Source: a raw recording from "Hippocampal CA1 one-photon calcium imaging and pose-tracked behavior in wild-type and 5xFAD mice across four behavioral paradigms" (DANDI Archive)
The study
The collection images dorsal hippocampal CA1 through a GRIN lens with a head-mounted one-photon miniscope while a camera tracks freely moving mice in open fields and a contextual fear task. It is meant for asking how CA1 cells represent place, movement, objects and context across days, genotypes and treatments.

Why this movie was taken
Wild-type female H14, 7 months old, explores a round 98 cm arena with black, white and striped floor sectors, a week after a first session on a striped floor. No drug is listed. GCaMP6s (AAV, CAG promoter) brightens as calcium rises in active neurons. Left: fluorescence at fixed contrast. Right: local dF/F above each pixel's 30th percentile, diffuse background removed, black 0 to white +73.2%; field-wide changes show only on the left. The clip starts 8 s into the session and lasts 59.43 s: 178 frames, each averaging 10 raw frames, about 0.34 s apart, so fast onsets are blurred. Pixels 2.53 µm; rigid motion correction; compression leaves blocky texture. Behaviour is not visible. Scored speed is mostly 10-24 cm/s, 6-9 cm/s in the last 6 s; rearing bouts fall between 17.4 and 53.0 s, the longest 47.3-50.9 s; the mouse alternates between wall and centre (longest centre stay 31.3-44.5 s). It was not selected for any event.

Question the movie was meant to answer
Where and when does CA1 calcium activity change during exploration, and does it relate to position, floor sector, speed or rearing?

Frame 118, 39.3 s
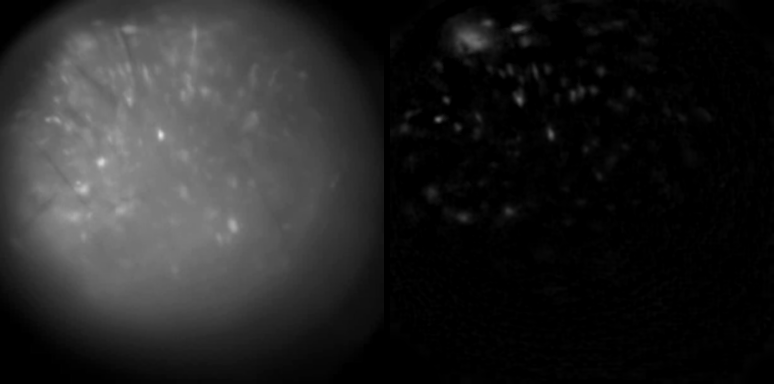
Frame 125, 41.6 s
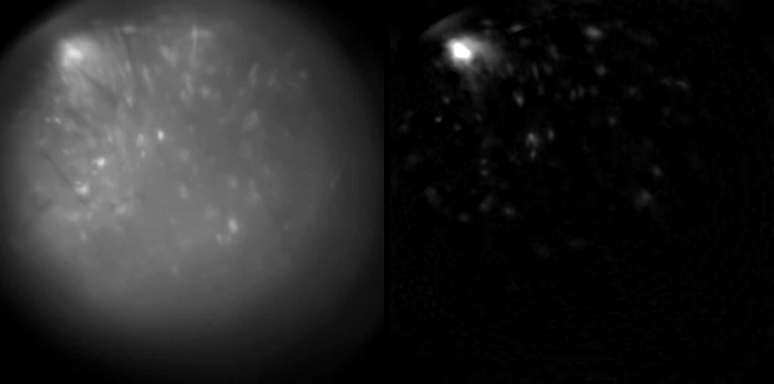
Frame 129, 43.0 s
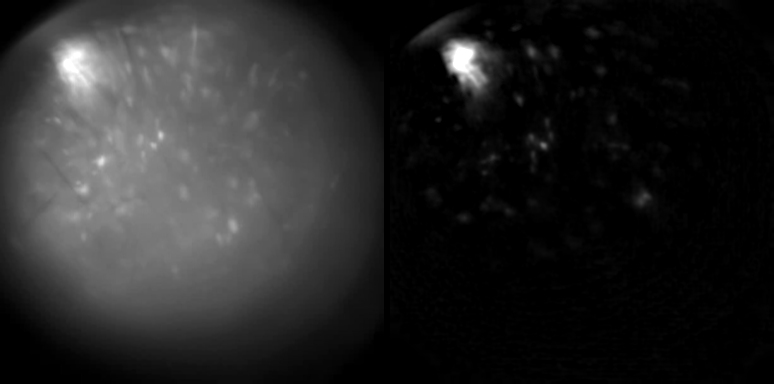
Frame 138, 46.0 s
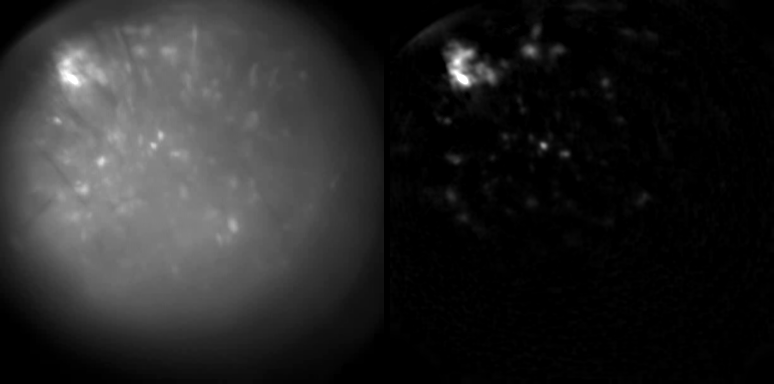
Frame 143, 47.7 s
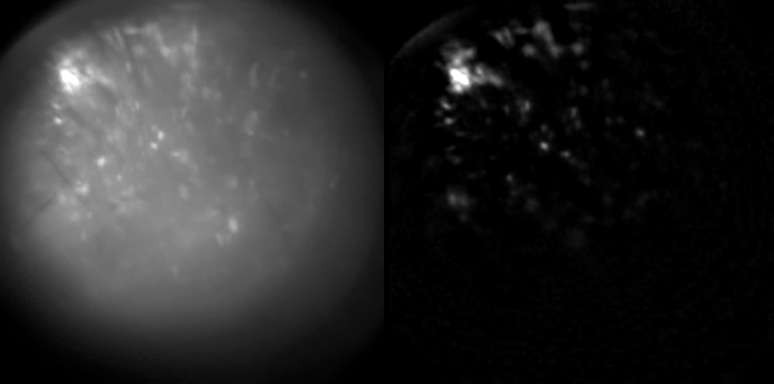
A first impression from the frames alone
Slow, confined calcium event that migrates while recovering from behind, in an exploring wild-type mouse. Seen: a glow appears at about 38 s, forms an intense core by 41.6 s, sends strands inward by 43.0 s, then stays bright for about 10 s while its outer part recovers and its brightest point moves along the margin and inward. By the notes it covers about 130 µm, fast at first and then roughly 10 µm/s. Scattered cells elsewhere keep their own timing. Known: hippocampal calcium microwaves reported after viral GCaMP expression move at 5-25 µm/s (PMC11265795). Inference: this could be a small microwave under a CAG vector. Strong clustered firing, an astrocyte event or a local seizure-like focus are alternatives. If it is a microwave, cells at this site could contaminate place, rearing or genotype analyses.

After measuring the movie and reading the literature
Creeping calcium flare in an exploring mouse's hippocampus
In one event in one healthy mouse running around an arena, a small patch of hippocampus lit up in order from its edge inward and stayed bright for about ten seconds, resembling a known side effect of high-dose virally delivered calcium sensors, although groups of cells firing in turn could look the same.

What could not be tested comes first. Per-cell onsets at 30 Hz, expression level, LFP and whole-session repeats against position are unavailable; the cell-order test that could be run was not significant (p 0.058). Cause and cell type are therefore inference.

What is seen. In one event, of five measured at two marginal sites in this clip, CA1 tissue at the field edge glowed from 38.5 s, formed an intense core by 41.6 s and reached about 184 µm equivalent diameter by 43 s. Onset is ordered from the edge inward over about 100 µm, then flat. Recovery is ordered too, and the inner part stays bright some ten seconds longer. None of 51 other active patches across six movies was as well ordered, though those windows overlap and are not independent. The first reader's description holds, with two corrections: the start runs at about 38-47 µm/s, and the late shift is partly a renewed pulse at 47-49 s shared with cells elsewhere.

What it may be. The vector is AAV-DJ-CAG-GCaMP6s at about 1x10^13 vg/mL. PMC11265795 describes confined, slow, plateau-like microwaves in CA1 at that titre with synapsin vectors, usually in larger volumes, and does not exclude other promoters. I give this about 40%. Against it: the start is faster than the published 5-25 µm/s, the patch smaller than 200-300 µm, and the other four events at these sites were near-simultaneous or lacked order over more than about a second. Most important, two fixed overlapping sources brightening in turn explain 98.5% of the signal and yield the same gradient, to within one frame. Neighbouring cell groups firing in sequence are thus equally likely, about 40%. Astrocytes, a seizure-like focus and artefact share the rest; the mouse kept running at about 15 cm/s.

Could processing have made it? It is present in the fluorescence panel, tissue shift is about 1 µm and clipping minor. Ten-frame averaging cannot create a spread of 2.7-4 s, but one-photon projection and scatter can blend separate sources into a smooth-looking front.

Repeats. One of five other movies (H19) has a weaker ordered patch; none has one of this size, including this mouse a week earlier. One-minute excerpts give no rate.

What is left as new, if the identification holds, is a microwave-like event under CAG in a freely exploring mouse, in a dataset whose record does not mention such events. Contamination of place or rearing analyses is a possibility, not shown. The decisive check is 30 Hz onset order per cell across the session.

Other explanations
1. Clustered, possibly physiological firing of two or more neighbouring groups of cells in turn, about 40%, equal to the favoured reading. For: two-source model 98.5%; the 4-6 s event at the same site is near-simultaneous, site B peaks with it, and 65% of its half-maximum area is shared with the later event; second pulse coincides with wider activity and the start of rearing at 47.3 s. Against: ordered recovery over more than 10 s, area 13 times the clip median, 0 of 51 other patches as well ordered. The two A events fall in different recorded floor sectors (white; black 1 then stripes), but exact position is not available.
2. Astrocyte event, about 10%. For: CAG is not neuron-specific (established knowledge), diffuse glow, slow late part. Against: rise in 1-2 s, median half-width 4.7 s, cell-sized bodies in the patch.
3. Seizure focus or spreading depolarization, about 5%. Against: confined, no rhythm resolved at 0.34 s, running continues; kainate waves in PMC4770289 were field-spreading with 16-69 s width.
4. Processing or optical artefact, about 5%. Seen in the left panel, so not made by the dF/F panel or its background subtraction. Ten-frame averaging blurs onsets by about 0.34 s, which cannot create a 2.7-4 s spread but hides fast steps. One-photon projection and scatter can blend separate sources into an apparent smooth front and inflate its speed and area. The lens edge may truncate the patch and the 59 s excerpt hides repeats. Motion is about 1 µm.

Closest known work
Nearest: PMC11265795 (opened). Same: CA1, wild-type mice included, about 1x10^13 vg/ml AAV, confined, slow, plateau-like. Differs: synapsin promoter, two-photon, 500-1000 nl at most sites, 200-300 µm, 5-25 µm/s. The authors say other promoters are not excluded. Left as new, if the identification holds: CAG promoter, one-photon, freely exploring mouse, faster start and smaller patch.
PMC4770289 (opened by keyword): kainate calcium waves, one-photon CA1, freely behaving; drug-induced, spreading across the field.
PMC8775446 (opened by keyword): AAV-DJ-CAG-GCaMP6s 500 nl, CA1 miniscope; no wave passage returned.
PMC11089000 and PMC10998915 (not opened, abstracts only): hippocampal astrocyte activity on a seconds scale; GCaMP6s-induced seizures in dentate gyrus.

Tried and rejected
- Continuous travel as the only reading: rejected, because a two-fixed-source model reproduces the gradient. My first draft treated the decomposition as excluding this; it excludes only one source.
- Cell-scale order: rho 0.62, p 0.058 in A2; rho 0.75, p 0.024 in the earlier event, which has no pixel gradient, so this small test is unreliable.
- Local-contrast onset fit: R2 0.22.
- Site B at 53-55 s as a second wave: onset R2 0.70 but 0.7 s span, about two frames, and no decay gradient (R2 0.02).
- H23's large area at 0.7 s looks like several separate elongated cells.
- Edge maxima in H04 and H14 session 1 lie in the dim rim and were not counted.

